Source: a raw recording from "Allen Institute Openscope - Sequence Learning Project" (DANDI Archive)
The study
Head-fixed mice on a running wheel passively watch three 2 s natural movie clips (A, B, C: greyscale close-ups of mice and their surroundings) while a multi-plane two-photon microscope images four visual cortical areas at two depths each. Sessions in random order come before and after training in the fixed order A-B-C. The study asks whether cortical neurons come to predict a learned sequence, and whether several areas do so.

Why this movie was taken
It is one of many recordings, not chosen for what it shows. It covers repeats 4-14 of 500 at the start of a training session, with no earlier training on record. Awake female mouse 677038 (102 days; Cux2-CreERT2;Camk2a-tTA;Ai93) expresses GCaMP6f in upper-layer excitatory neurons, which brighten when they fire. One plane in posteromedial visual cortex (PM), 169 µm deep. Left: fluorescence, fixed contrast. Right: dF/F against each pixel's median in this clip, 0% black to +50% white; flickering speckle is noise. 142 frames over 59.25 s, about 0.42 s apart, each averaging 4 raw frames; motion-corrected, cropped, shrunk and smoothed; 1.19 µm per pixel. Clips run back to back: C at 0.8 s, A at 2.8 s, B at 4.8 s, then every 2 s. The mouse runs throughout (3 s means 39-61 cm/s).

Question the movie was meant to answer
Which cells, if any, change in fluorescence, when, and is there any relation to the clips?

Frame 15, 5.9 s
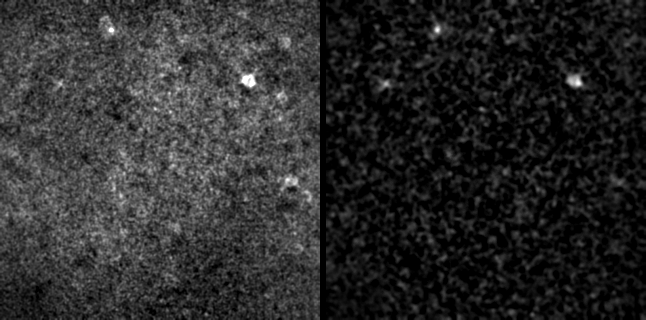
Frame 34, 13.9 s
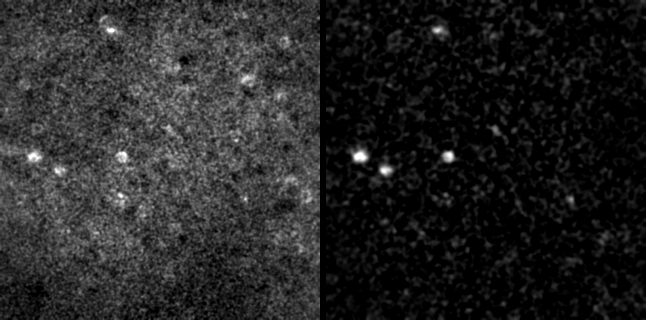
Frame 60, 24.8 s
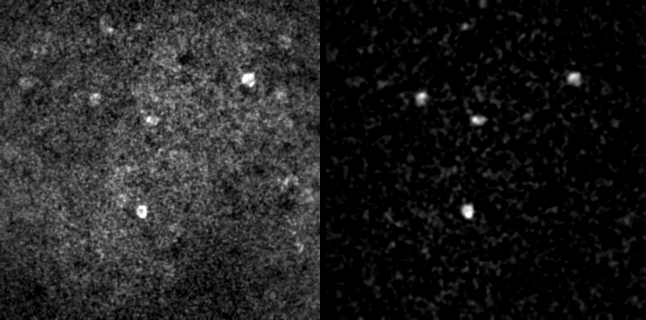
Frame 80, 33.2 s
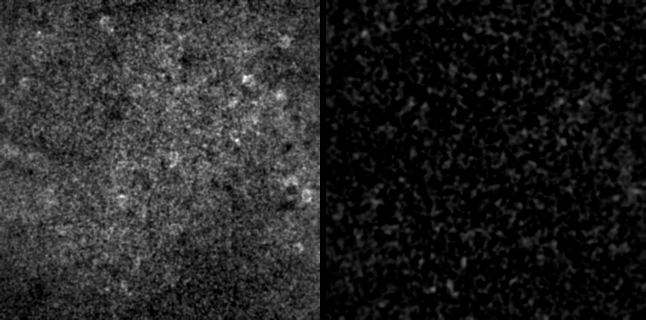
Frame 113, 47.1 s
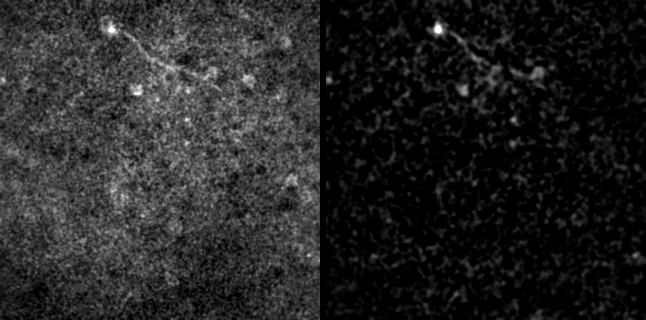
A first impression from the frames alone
The probable dendritic arbor lights different branches in different events. Frames: at 5.0 s (frame 13) a fork lights whose upper arm is bright, while the stretch between fork and spot is weaker in dF/F. That upper arm is at most a faint blob at 13.4 and 16.8 s and is not clear at 47.1 or 59.2 s. The short branch on the other side is clear at 16.8, 35.3 and 59.2 s, all in early B. It is not clear at 5.0 or 47.1 s (early B), or at 13.4 or 43.7 s (early C). Knowledge: branches can differ in back-propagation and in local dendritic spikes. Inference: calcium entry may be branch-selective and may depend on the clip. Two crossing neurons, a small focus shift or noise could give the same picture.

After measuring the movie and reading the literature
The odd "branch" is probably another cell
A dendrite that seemed to light different branches at different times mostly brightens as one unit within the noise, and its one odd "branch" follows a different time course and once lit when the rest did not, so it is more likely part of a neighbouring cell, although one plane cannot prove that.

The claim needs a depth stack, or all 500 repeats at the raw 10 Hz, to show which cell each process belongs to. Neither can be had here, and two other sessions of the same mouse do not resolve the branches. What follows concerns one arbor, in one plane, over 59 s.

A compact bright spot beside a resting soma flashes together with thin processes that look like its dendrites. The first reader saw different branches in different flashes and suggested branch-selective, perhaps clip-dependent calcium entry.

The most striking part is real: at 5.0 s an upper arm lights far above noise (z 8.7). Its signal is mostly one elongated patch, 16 by 6 µm, wider than the 4 µm dendrite. That patch lights just after clip B starts on 5 of 10 repeats and on none of 10 A or 10 C onsets. The arbor lights on 8 of 10 B onsets: 4 with the patch, 4 without. Once, at 29.0 s, the patch lit with the arbor at only z 1.5. In three of four shared events the patch had collapsed by the next frame while the arbor was still growing. The simplest reading is a second, B-responsive cell lying near the first.

Several measurements go against that reading. Four of five patch events coincide with the arbor, although that is the rate B onsets alone predict. The fifth came with a small rise of the spot (121 counts, matched in 5% of quiet frames), so a weak arbor event is possible. A faint link runs to the fork at 5.0 s, and no continuation across the trunk was found. A local dendritic event is therefore less likely, not excluded.

The remaining branches rise together: four segments over 14 event frames fit constant ratios (chi2 41.4, 39 df, p 0.36). The opposite branch is expected at only about 2.5 noise standard deviations per frame, so its absences are unsurprising. It did look weaker in three clip-C events (permutation p 0.036), and the proximal stretch was weak at 5.0 s (z -2.8); both were found after looking.

A single optical section merges neighbouring fibres, four-frame averaging hides sub-second order, and a ten-cycle excerpt leaves few events; together these could make one flash look branch-selective. In-plane shifts are too small to do so, but running could shift focus.

The record mentions no dendrites and no source paper was found. The nearest paper, PMC6821494, already reports mostly global events with rare independent branch activity. Nothing new is established.

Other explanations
1. Branch-local dendritic calcium event in the same neuron, about 0.12. For: the patch points at the fork; faint link at 5.0 s; 4 of 5 patch events occur with the arbor and the fifth with a small spot rise. Against: co-occurrence is at the rate expected from B onsets alone (8 of 10); link dark at 29.0 s; patch thicker than the dendrite; opposite time course in 3 of 4 shared events. These would also be possible for a local event, so it is not excluded.
2. Clip-dependent back-propagation into the opposite branch, about 0.05. For: B/C ratio z 2.7, event permutation p 0.036. Against: 3 C events, post hoc, overall constant-ratio fit adequate (p 0.36).
3. Focus or motion, below 0.05 for the patch: in-plane shifts at most 0.5 px, and 0 of 400 control regions follow. Focus proxies are weak: at frame 13 one resting-cell contrast was at the 1st percentile, vessel contrast and correlation at the 87th and 63rd. The mouse ran at 39-61 cm/s, so z shifts could affect the faint segments.
4. Noise: can explain the opposite-branch on/off calls, not the patch (z up to 11).

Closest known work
Nearest: PMC6821494 (opened in passages): L2/3 and L5 dendrites in awake motor cortex; most dendritic transients coincide with global events, low rates of independent branch activity, branch-specific persistence shown. Same: mostly global arbor events. Differs: traced 3D arbors, motion control, motor cortex. 
PMC6974354 (opened in passages): L5 V1 tuft; sibling branches r about 0.92, 3% of transients branch-specific, unaffected by visual stimulation or running; Figure 1B caption shows a branch of a different neuron in the same field, the present best explanation. Differs: L5, V1, z-stacks. 
PMC8397750 (opened in passages): L2/3 V1 somata give precisely timed, gain-variable responses to natural clips; same kind as the patch firing at some B onsets. 
PMC10849505 (opened, three keywords): sequence learning in L2/3 V1; nothing on branches in the passage shown. 
PMC5823956 (abstract only): contamination by out-of-focus light and neighbouring cells. 
Left as new: nothing established; only an unproven single-cell lead.

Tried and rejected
Spot-to-branch ratios: the spot saturates. The claim that the upper arm lights only once: overturned by a tighter patch ROI. The claim that the spot was silent at 29.0 s: withdrawn, it was at the median and rising. Continuation of the arm across the trunk: not detected (z 0.1-1.2). Light leak at B onset: frame means at B (723-750) overlap A (729-760) and C (728-761), and control ROIs do not follow. Circular shifts: true B alignment ranks first of 142, with the listed runners-up at multiples of the 6 s cycle; without the 5.0 s event it ranks 7th, and the five best listed shifts are again near-multiples of 6 s. Other same-mouse sessions: branches not resolved.

